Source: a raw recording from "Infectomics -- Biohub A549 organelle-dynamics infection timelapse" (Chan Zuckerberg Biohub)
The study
Live A549 human lung adenocarcinoma cells carrying a fluorescent organelle reporter are filmed in 3D on Mantis, a label-free and light-sheet microscope, uninfected or infected with Zika or Dengue virus. The fields listed for this marker are uninfected (wells B1, B4) or Dengue at MOI 5 (B2, C4).

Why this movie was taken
It is one of 12 uninfected control fields, with no virus or vehicle added, for comparison with infected wells. Nobody chose it for what it shows. Top: fluorescence, green = TOMM20 (mitochondria). The archive lists a magenta viral sensor, but this well shows only background there, so its cells appear to lack it. Bottom: label-free phase of the same field, one plane. 33 frames, 28.3 min apart, from 3.5 to 18.58 h after the other wells were infected; 0.178 µm per pixel. Fluorescence was not recorded in frames 3, 19 and 29. It is a projection that may not span the cells' whole depth, shown at gamma 0.7 with fixed contrast; the brightest parts can saturate. Bleaching, drift and focus are uncorrected. Other fields of this well may show the same cells.

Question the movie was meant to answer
Without virus, how do the mitochondrial signal and the cells' shape, position and number behave over about 15 h, as a baseline for infected wells?

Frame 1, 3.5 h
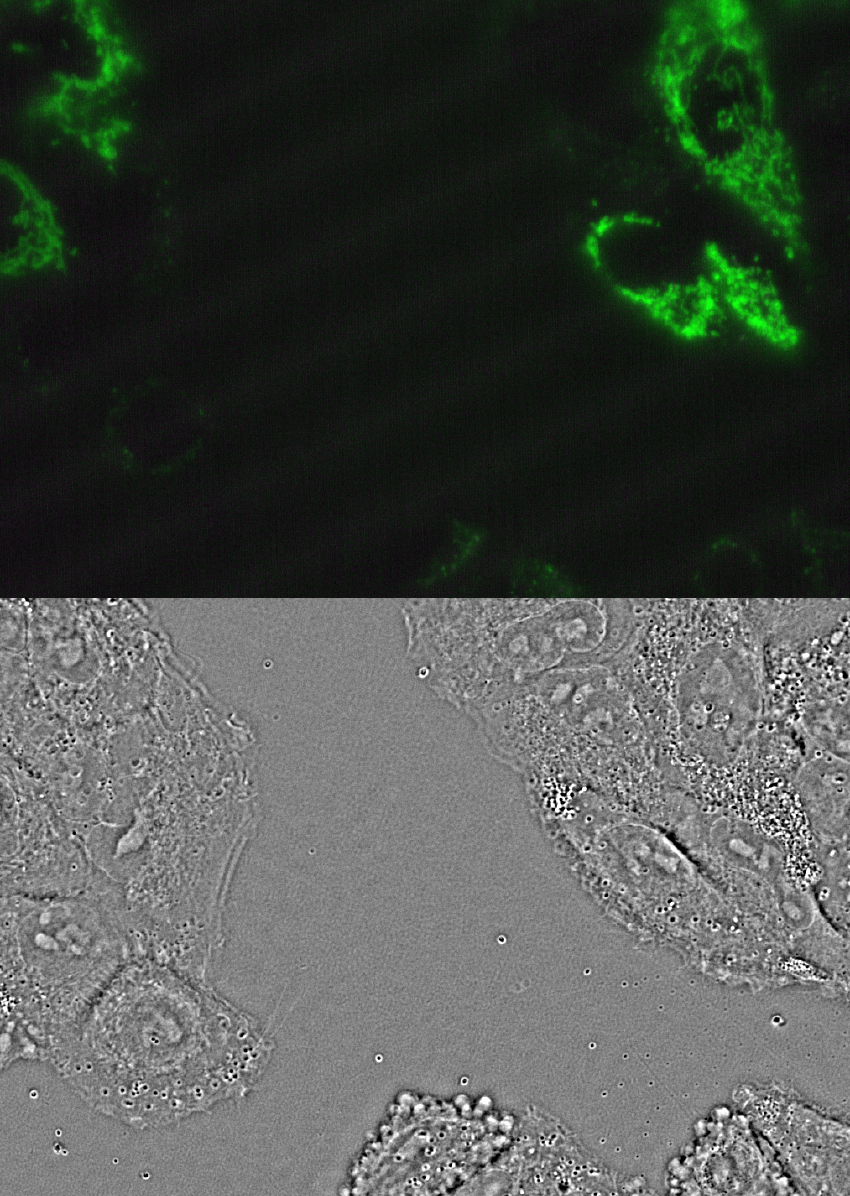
These are A549 cells, a human lung adenocarcinoma line that grows as flat epithelial islands, here uninfected. TOMM20 is a receptor of the outer-membrane complex that admits nuclear-encoded proteins into mitochondria, so the reporter outlines these organelles. In healthy cells, mitochondria fuse, divide and move along microtubules, usually concentrating near the nucleus. Dengue replicates on ER membranes, and in A549 cells it has been reported to impair mitochondrial fusion by cleaving mitofusins [PMC4696832], so this field tests how much the network and the cells change without virus.

The cells are mostly spread and in interphase, with intact nuclear outlines and prominent nucleoli. Two islands face each other across open substrate, and thin fibres at the lower-left cell's margin suggest adhesion or recent retraction. Two cells along the bottom edge carry rounded blebs, which could mean stress, early death or respreading after division.

Reporter level differs greatly between cells: a few on the right and upper left are bright, while many neighbours are dim or dark, probably from uneven expression rather than a lack of mitochondria. The upper-right cell has a threadlike network around and partly over its nucleus. Beside it, mitochondria curve around the nucleus of an island-edge cell and thicken on one side. A second dense mass of short pieces lies across a narrow gap, along the adjoining cell's nucleus, so the two masses probably belong to these two neighbours.

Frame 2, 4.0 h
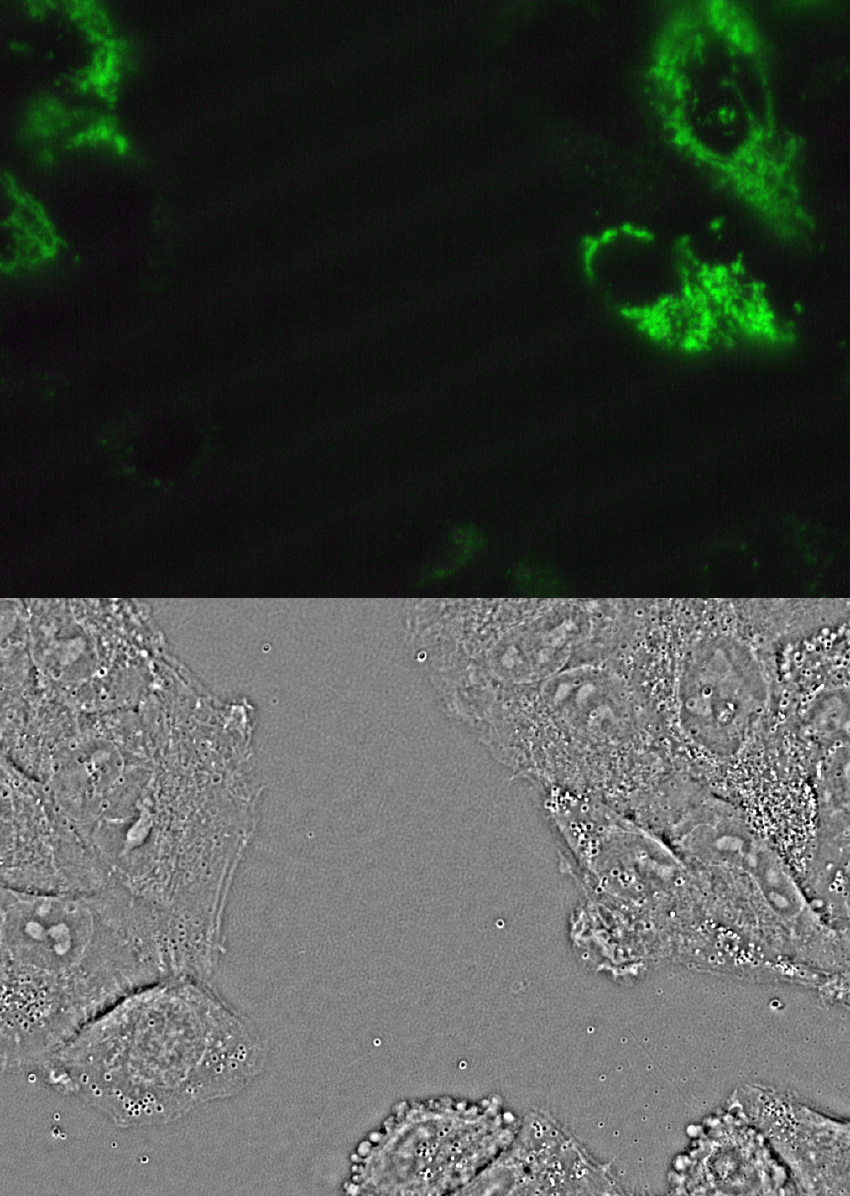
Mitochondria of two adjoining cells draw together at their border while the margin of the right island remodels. At 3.5 h a narrow gap separated the TOMM20 mass beside the edge cell's nucleus from the one along its neighbour's nucleus; now short mitochondria fill the gap, and only a few pieces lie apart. Microtubule transport could do this well within 28 min, but a change in cell shape or overlap could also push the two sets together. The arc around the edge cell's nucleus persists, so its overall polarity holds.

Next to this cell, the broad, smooth margin has pulled back in places and gathered into a ruffled fold, probably as actomyosin contraction and weakened adhesion outpaced protrusion. The lower-left cell has lost the thin fibres at its edge, consistent with retraction fibres detaching.

Both bottom-edge cells keep their blebs without respreading or detaching, so stress and late respreading both remain possible. The upper-right network looks softer, which focus could explain; its threads are still visible, with no clear fragmentation.

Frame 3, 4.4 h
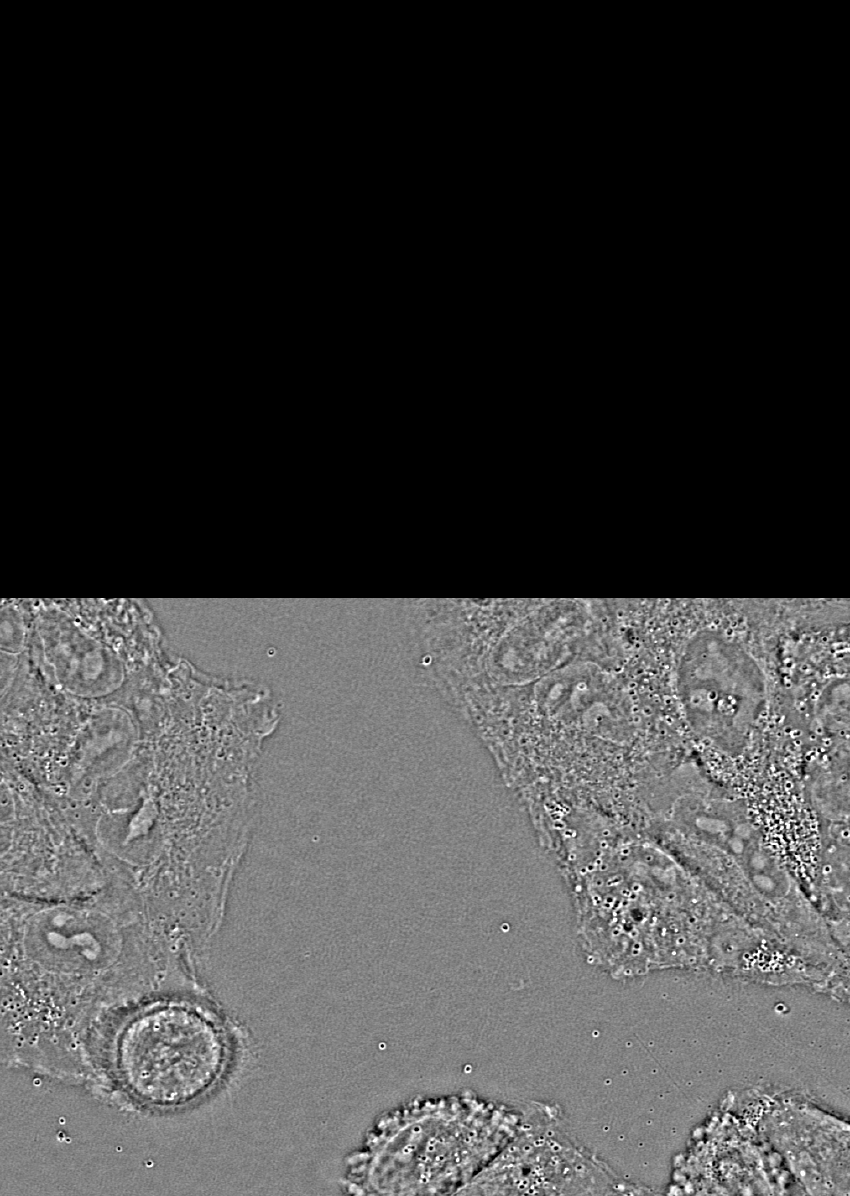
The lower-left cell has rounded up, probably entering mitosis. Within one interval it has gone from a flat, spread cell to a smooth sphere about 16 µm across, with a thin fringe still anchored around it. Its granular nuclear region without obvious nucleoli at 4.0 h fits prophase, so the margin fibres lost then may have been an early sign of this rounding. In mitotic cells generally, adhesions loosen while cortical actomyosin tension and osmotic pressure drive rounding, making room for the spindle. No chromosome plate is clear yet, so detachment under stress is not excluded, though the smooth, bleb-free surface argues against apoptosis.

The right-hand island-edge cell has spread its ruffled fold into a smooth margin, so that retraction was a reversible cycle. Both bottom-edge cells now carry smaller blebs, which favours recovery or respreading over progressive death. TOMM20 was not recorded here, so mitochondrial changes cannot be judged.

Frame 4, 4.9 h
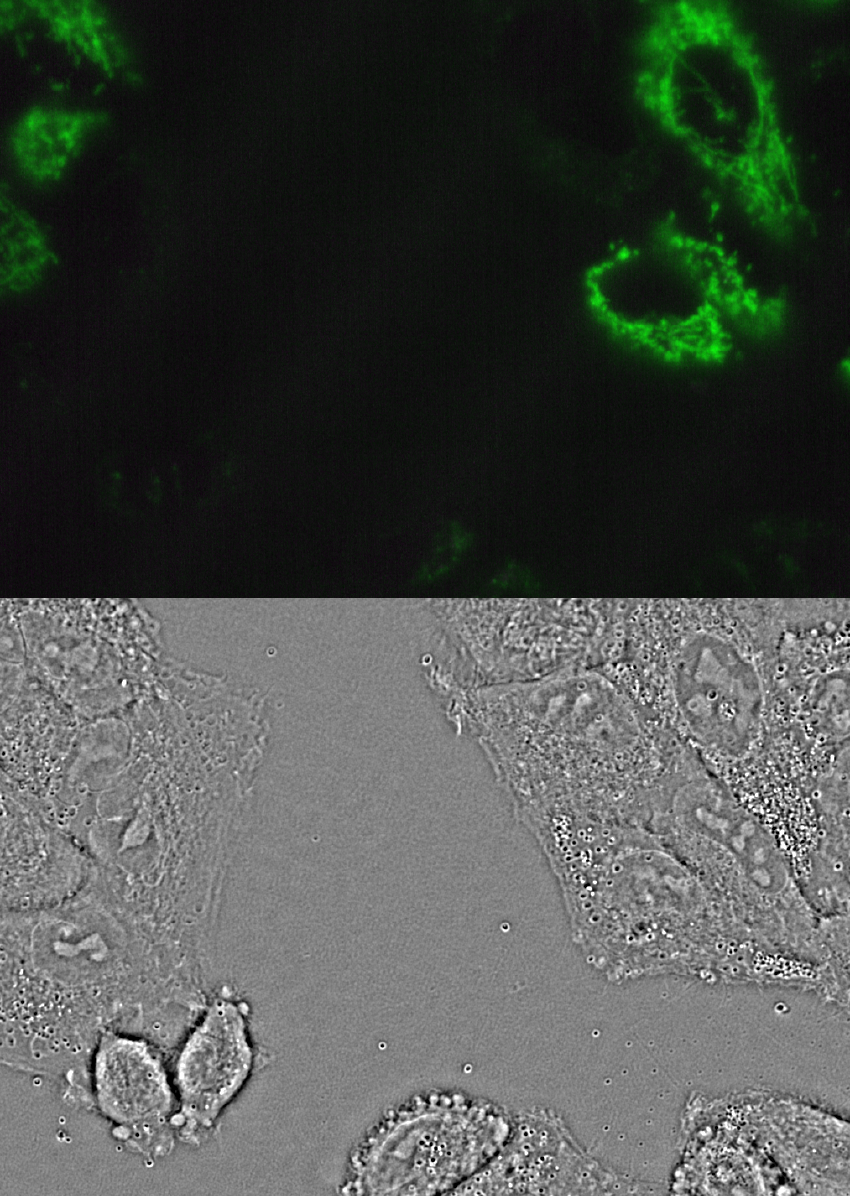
The lower-left cell has divided, settling the question from 4.4 h: its rounding was mitotic. Two compact daughters now lie side by side, so anaphase and most of furrow ingression fit within 28 min; whether a thin bridge still joins them is unresolved. In dividing cells generally, an actomyosin ring pinches the middle while cortical blebs release pressure, which probably explains the blebs on both daughters. TOMM20 is too dim here to judge how mitochondria were shared.

At the top of the right island a second cell is probably entering mitosis: the nucleoli still faintly visible at 4.4 h have gone and its nucleus is coarsely granular, fitting prophase. A dark seam has opened along its neighbour, and the margin beside it has pulled back into fibres and a ruffled tuft, as expected if the cell is starting to contract.

The bright upper-right cell again shows distinct mitochondrial threads, including some across its nucleus, so its softer look at 4.0 h was probably focus. The island-edge cell keeps its perinuclear arc, and a narrow gap again divides its TOMM20 from its neighbour's, so the filling at 4.0 h was not lasting. The bottom-edge cells remain attached, the left one still beaded with blebs.

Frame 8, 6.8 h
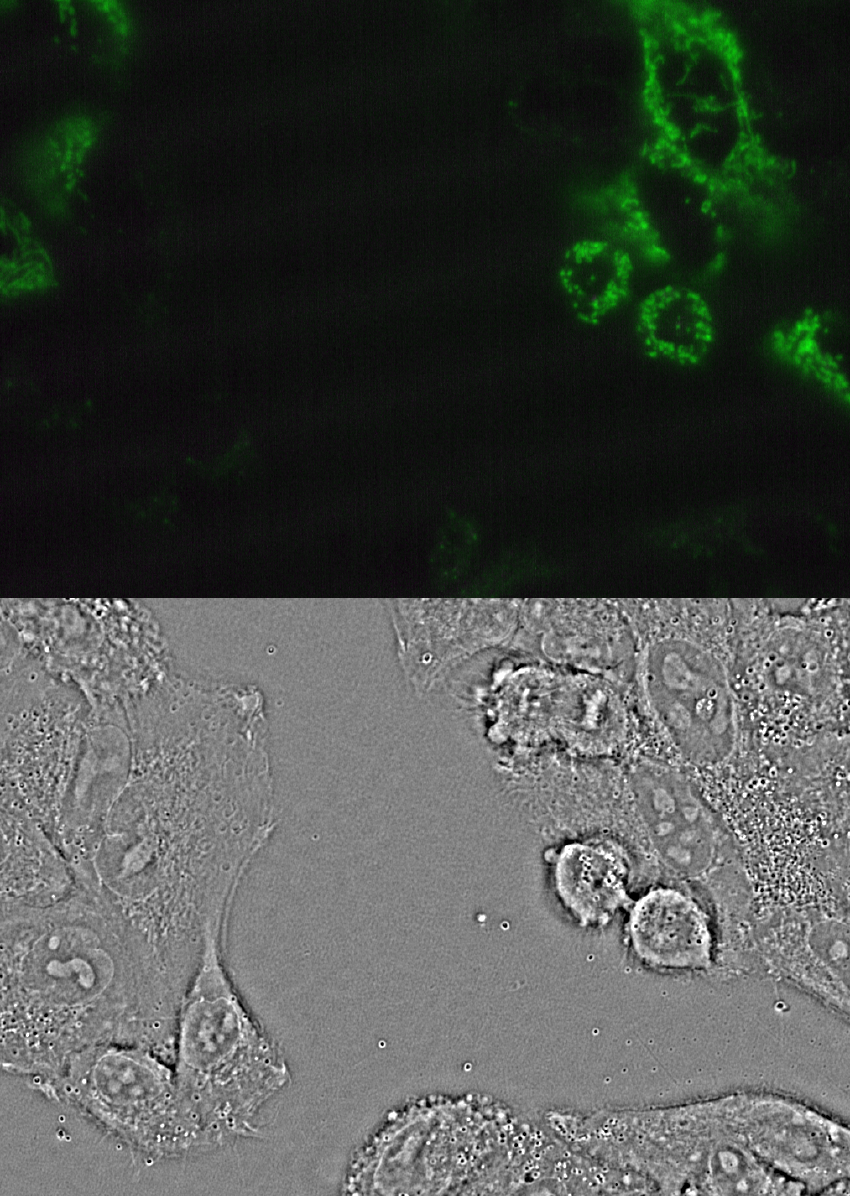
Three cells of the right island divide, and the bright one at its edge shows how mitochondria are shared. It is still flat at 5.9 h, rounded by 6.3 h, and by 6.8 h forms two daughters touching at a narrow, probably midbody-containing neck. TOMM20 goes from short threads to small pieces scattered through the rounded cell, then rings each daughter in roughly similar amounts. In other mitotic cells, mitotic kinases including CDK1 drive Drp1-dependent fission, and dispersed fragments help both daughters inherit mitochondria [PMC8595210]; that probably happens here. The neighbour keeps its own TOMM20 mass around its nucleus throughout, untouched by the edge cell's mitosis.

At the island's top edge, the cell that looked prophase at 4.9 h appears at 5.4 h as two rounded, blebbing bodies, one with a dense chromatin-like band, partly outside the field. Both are flat and granular by 5.9 h, and separate nuclei lie there by 6.3 h, so it divided and respread within about an hour. Just below, a cell flat at 6.3 h is now contracted and blebbing, with two separated dense bars that suggest anaphase.

The lower-left daughters had flattened by 5.4 h and now show nucleoli, so they have re-entered interphase. The right bottom-edge cells have also spread, while the left one stays beaded.

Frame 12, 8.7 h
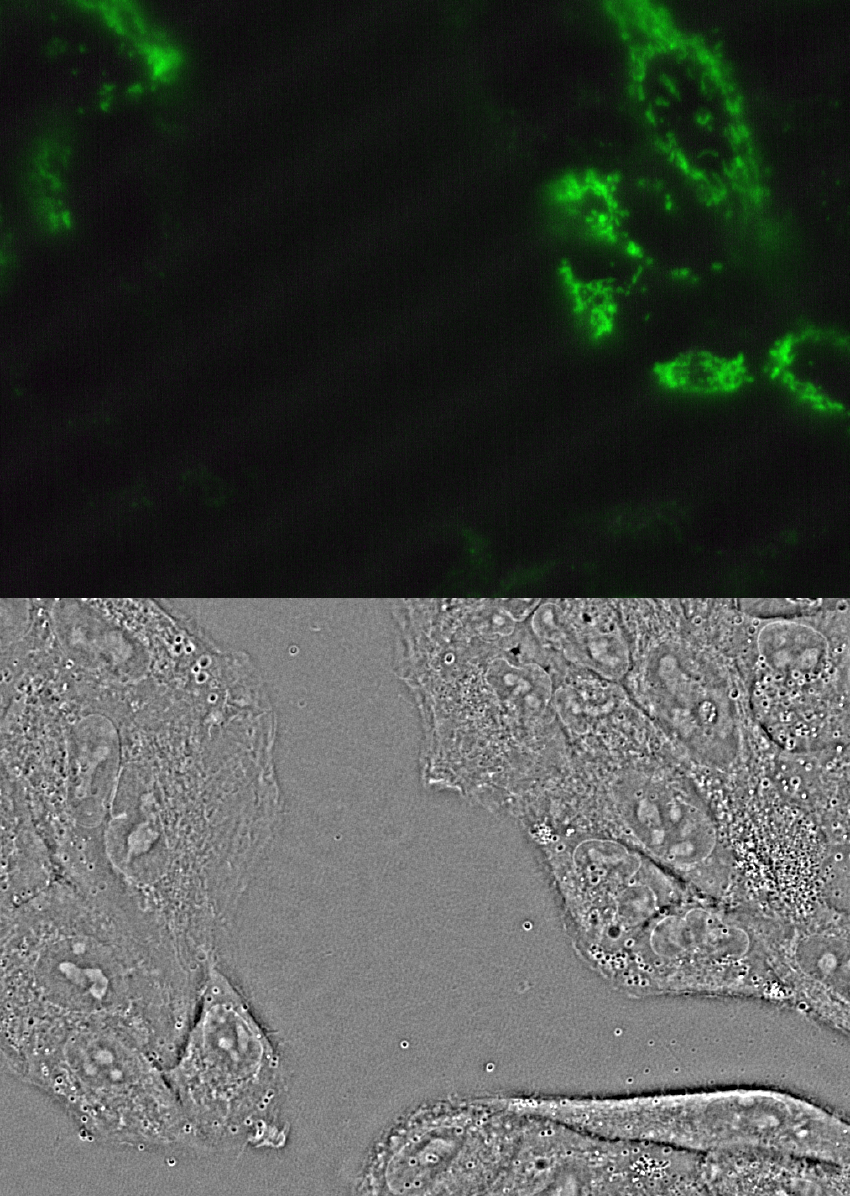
Both later divisions in the right island end with the daughters rejoining the epithelial sheet. The bright edge pair is already reattaching and flattening at 7.3 h, and by 8.7 h both cells are spread along the free edge with clear nuclear outlines. The upper one shows two adjoining rounded nuclear profiles from 8.2 h, one smaller, possibly a lobed nucleus or uneven chromosome segregation. Their TOMM20 changes from separate pieces ringing each round cell to dense, more connected-looking clusters, mostly between nucleus and free edge. Falling Drp1 activity and renewed fusion after mitosis probably contribute, while microtubules or the cells' asymmetric spreading could place the clusters; packing and limited resolution can mimic fusion.

The higher contracted cell has flattened by 7.3 h, and two neighbouring nuclei with nucleoli now occupy its place, supporting the anaphase reading.

The neighbour between these families keeps its dense mitochondrial mass, but its perinuclear arc thins to scattered pieces, through redistribution or depth changes. The left bottom-edge cell has lost most of its blebs and flattened, so its earlier beading looks reversible rather than a course toward death.

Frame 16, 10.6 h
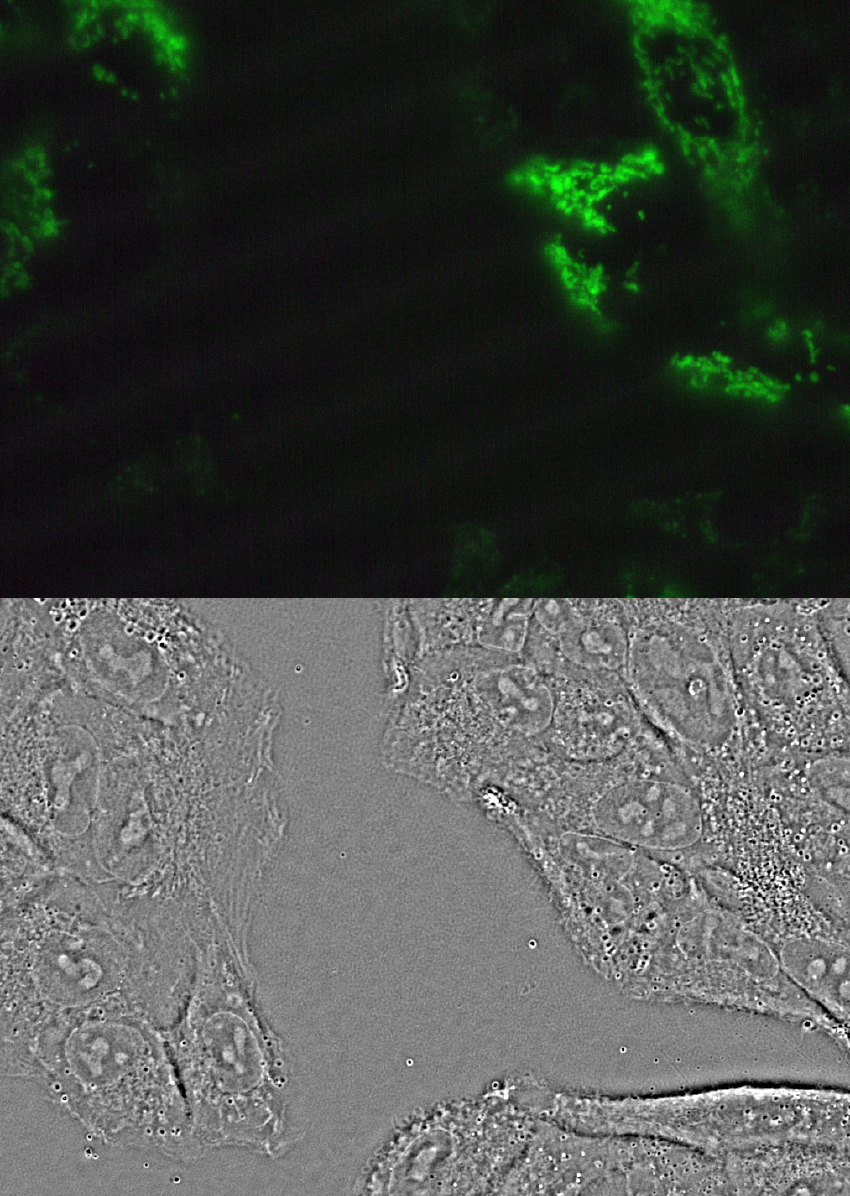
The bright neighbour above the edge daughters polarises its mitochondria toward the free margin. Its TOMM20 mass becomes a crescent capping that side of the nucleus: one arm, visible from 9.2 h, lengthens along the nucleus, and by 10.6 h a second points at a ruffled notch in the margin. The pieces on the nucleus's far side are largely gone, which favours redistribution over the depth change considered at 8.7 h. Microtubule motors could carry them, but nuclear movement or changing cell thickness could contribute.

The edge daughters keep flattening and the dark boundary between them fades. Their clusters stay on the free-edge side, and the lower one stretches along the margin, so the asymmetry outlasts mitotic exit. Farther right, a cell's perinuclear ring opens into scattered pieces while its nucleus looks intact, so relocation out of view is likelier than damage.

The lower corner of the island's upper-left lamella advances about 7–9 µm, mostly by 9.2 h as a beaded bulge that then flattens. At the left border, a cell lying mostly outside the field shows a tall, bright rim at 10.1 h that is flattening by 10.6 h, perhaps another division, though only its edge is visible. No death is visible.

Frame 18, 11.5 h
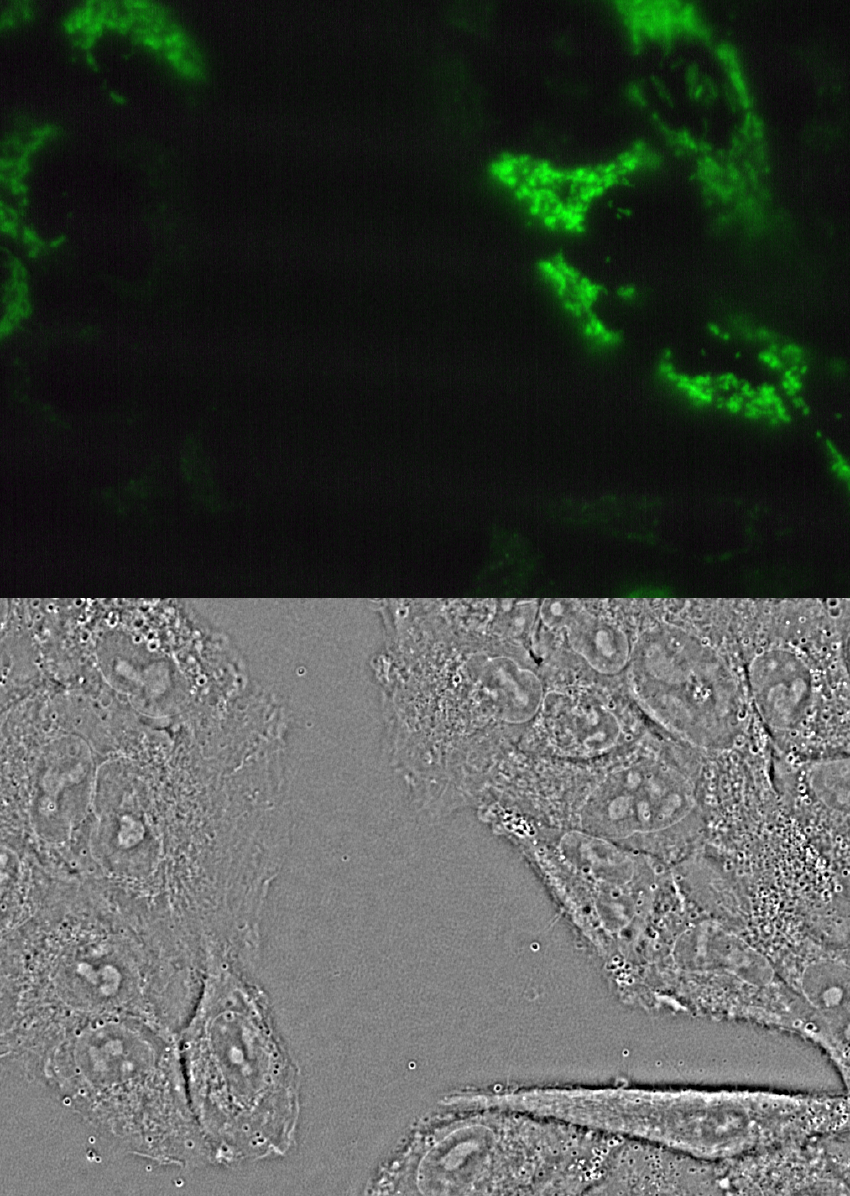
The right island keeps rearranging its edge without dividing. In the cell to the right of the lower edge daughter, whose perinuclear ring had opened by 10.6 h, short TOMM20-labelled mitochondria regather. Scattered pieces become a cluster along its border with the daughter by 11.0 h, and by 11.5 h the cluster abuts the daughter's free-edge mass, so the two together look like one arc around the daughter's nucleus. A cell boundary runs between them, so most of that arc probably belongs to the neighbour. Transport along microtubules could do this, and their reappearance favours relocation over damage, as suggested at 10.6 h. The bright cell above fills in its crescent, keeping its bias toward the free margin. Rounder pieces at 11.5 h are probably defocus, not fission, since the upper-right threads also soften.

The upper-left lamella thins and resumes advancing by a few micrometres, probably through actin-driven protrusion. Below, the open gap pinches closed at the field's right side as the two margins meet there, while the bottom-edge cell narrows into a spindle, consistent with tension along its long axis.

